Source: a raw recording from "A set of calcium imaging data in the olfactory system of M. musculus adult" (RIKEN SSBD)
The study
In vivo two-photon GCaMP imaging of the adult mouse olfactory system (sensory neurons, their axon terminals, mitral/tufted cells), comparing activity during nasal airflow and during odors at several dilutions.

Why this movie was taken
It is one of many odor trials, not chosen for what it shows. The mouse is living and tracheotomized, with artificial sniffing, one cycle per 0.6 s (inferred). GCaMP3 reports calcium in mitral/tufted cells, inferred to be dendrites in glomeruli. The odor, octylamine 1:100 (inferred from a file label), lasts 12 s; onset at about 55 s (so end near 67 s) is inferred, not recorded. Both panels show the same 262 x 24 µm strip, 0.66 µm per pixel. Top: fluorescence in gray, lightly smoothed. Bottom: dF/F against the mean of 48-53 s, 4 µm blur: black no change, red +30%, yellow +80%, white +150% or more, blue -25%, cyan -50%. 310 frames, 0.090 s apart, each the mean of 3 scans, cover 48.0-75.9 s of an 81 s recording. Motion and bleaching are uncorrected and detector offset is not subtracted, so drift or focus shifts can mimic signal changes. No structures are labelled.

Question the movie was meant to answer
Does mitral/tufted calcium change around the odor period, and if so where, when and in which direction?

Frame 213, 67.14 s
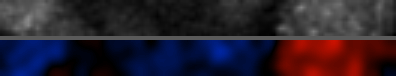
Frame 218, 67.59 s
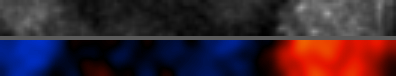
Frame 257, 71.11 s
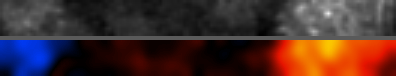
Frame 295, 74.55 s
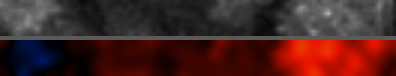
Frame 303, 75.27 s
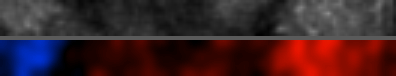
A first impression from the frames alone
Second excitation of the far tufts, starting near the inferred odor end after they had waned to rest. Seen: after falling to about reference at 66.15 and 66.8 s, far calcium ramps from about +17% (67.05-67.23 s) to +33% (67.59 s) and +65% (68.8 s), holds to about 70 s, then declines over several seconds with sniff pulses still riding on it. My earlier trial comparison found it in all four octylamine trials. Established: GCaMP3 decay is far shorter than this, so drive must continue, and mitral/tufted off responses exist. Inference: a waning response that returns when odor should be falling also fits high-affinity sensory neurons that were overdriven during the odor (depolarization block or saturated transduction) and fire again at lower concentration. Release from presynaptic or interneuron inhibition would look the same here. If lingering octylamine is the drive, this is a low-concentration on response rather than an off response.

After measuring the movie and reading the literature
Faded smell response returns as odor ends
In four of four recordings of one patch of smell-relay nerve fibers in a mouse, the response to about 12 seconds of octylamine faded almost to rest, then rose again to more than half its first peak at about the time the odor probably ended; the cause was not tested.

What is missing comes first: no odor trace, blank trial, other dilution, varied duration or sensory-terminal movie was available. The cause of this event is therefore untested. What is seen comes from one field in 4 of 4 trials of one odor at one dilution.

The strip shows mitral/tufted dendrites (inferred), with a responsive glomerulus at each end. Both light up at about 55 s. The far one peaks near 56 s, wanes over ten seconds and is close to its pre-odor level just before 67 s. It then rises again, to 52-63% of its first peak at 68.9-69.7 s, and takes about five more seconds to halve. The recording excerpt ends before it is back at rest.

It is not optical. Drift is half a micron or less, each frame averages only 0.09 s, and the near glomerulus moves the opposite way. In 4 of 4 trials the near glomerulus misses its sniff pulse at about 67.2 s, and the far trace leaves its own pattern at 66.96-67.14 s. Both therefore change together, about 12 s after onset, which supports the inferred odor end without proving it. The same pixels respond in the same proportions.

I favor, at about 50%, a glomerulus overdriven by strong odor and driven again as odor washes out. The rise takes about three sniffs. Estimated drive in the rebound is mostly continuous, as early in the odor, and more sniff-modulated later, at each indicator decay time tried. Many mitral/tufted glomeruli respond less at high concentration.

Several measurements go against a simple version. Sniff-locked pulses persist late in the odor, so sensory neurons are not wholly silenced. The far pulses shift from 81-90 degrees after the mid-strip rhythm to 183-201 during the odor, and do not return to the early value in the rebound (167-211) in 4 of 4. The near glomerulus has no rebound. Mid-strip ripple is reduced by the odor and partly recovers after it, so inhibition may be lifting; a true off response stands at about 33%. A valve or airflow effect, about 12%, needs a blank trial.

The nearest paper I opened, PMC8474650, found on and off responses together in 28 of 500 mitral/tufted glomerular measurements. Offset cells in the glomerular layer are also known. What is left is this time course and its sniff-resolved description. The source paper could not be opened, and may plot it. This is a robust new case of a known kind with an open mechanism.

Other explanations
1. Off response by release from presynaptic, periglomerular or lateral inhibition, or intrinsic rebound, with little odor left: about 33%. For: mid-strip ripple, presumed airflow response, falls during odor (13-15% to 5-6% by its end) and partly returns to 8-11%; mid signal recovers from about -25% to +10-20%, so some suppression lifts then. Offset duration alone does not exclude it. Against: lasts over 8 s with sniff locking; far leads mid recovery in 4 of 4 (mid 67.2-68.4 s), though mid is dimmer and less sensitive.
2. Airflow, pressure or valve change at 67 s: about 12%. For: no blank trial; in 4 of 4 near falls silent at once. Against: far has almost no pre-odor sniff ripple (0.4-1.4%); mid ripple resumes within a sniff or two, so airflow goes on.
3. Other cell class or out-of-focus neuropil: about 4%; the matching map argues against a different source.
4. Motion, focus, bleaching or display artefact: about 1%; opposite signs in one strip, 4 of 4 trials.

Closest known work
NEAREST: PMC8474650 (passages opened): two-photon M/T glomerular output; 28/500 measurements had an on and an off response, 2/500 an off response only, described as dynamics not seen in sensory input. Same: on plus off in one M/T glomerulus. Differs: 3-s pulses, other odors; passages read do not describe waning to rest and return, or sniff phase. Left as new: this time course for octylamine, with sniff-resolved drive and phase, in one glomerulus.
PMC11908152 (opened): nearly half of M/T glomeruli rise then fall with concentration, more so in sensitive ones, explained by inhibition; not a time course after offset.
PMC3578271 (opened): juxtaglomerular OFF cells (3%) and glomerular regions (2%), tied to offset by varying duration; different cells.
PMC6397952 (opened): M/T cells selective for concentration decrements; spikes, concentration steps.
PMC8059884 (opened): glutamate input to M/T cells adapts, facilitates or is suppressed over sniffs.
PMC4585128 (opened): habituation after 30-s odor is peripheral.
PMC4672005, PMC5890244 (opened): no offset rebound in passages found.
The last two searches were refused, so the overdrive literature is only partly covered.

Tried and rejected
Could projection, averaging or excerpting make it? Each frame is a mean of 3 scans (0.09 s), far shorter than an 8-s rise and decay; smoothing and color scale change amplitude, not timing; the excerpt ends at 75.9 s, so return to rest is not seen. Single-plane imaging limits identity, not the rise.
Rejected: motion or focus (<=0.75 px); repeated frames, saturation; a separate dendrite subset; field-wide rebound, since near goes negative; slow indicator decay, since the signal had fallen near reference first.
Withdrawn after checking: my statement that phase keeps sliding steadily through the rebound; it grows in the odor and then stays late, and in trial 10 it moves back slightly, 191 to 167 deg.
Limits: automatic timing of near's departure was unreliable (67.2-67.8 s in three trials, 73 s in one), so the missing pulse was used. Drive depth depends on assumed tau; depth is meaningless late in odor where mean drive is near zero. The first reader's +65% versus about +140% in gray is a display-scale difference. FOV2_9 failed to open.

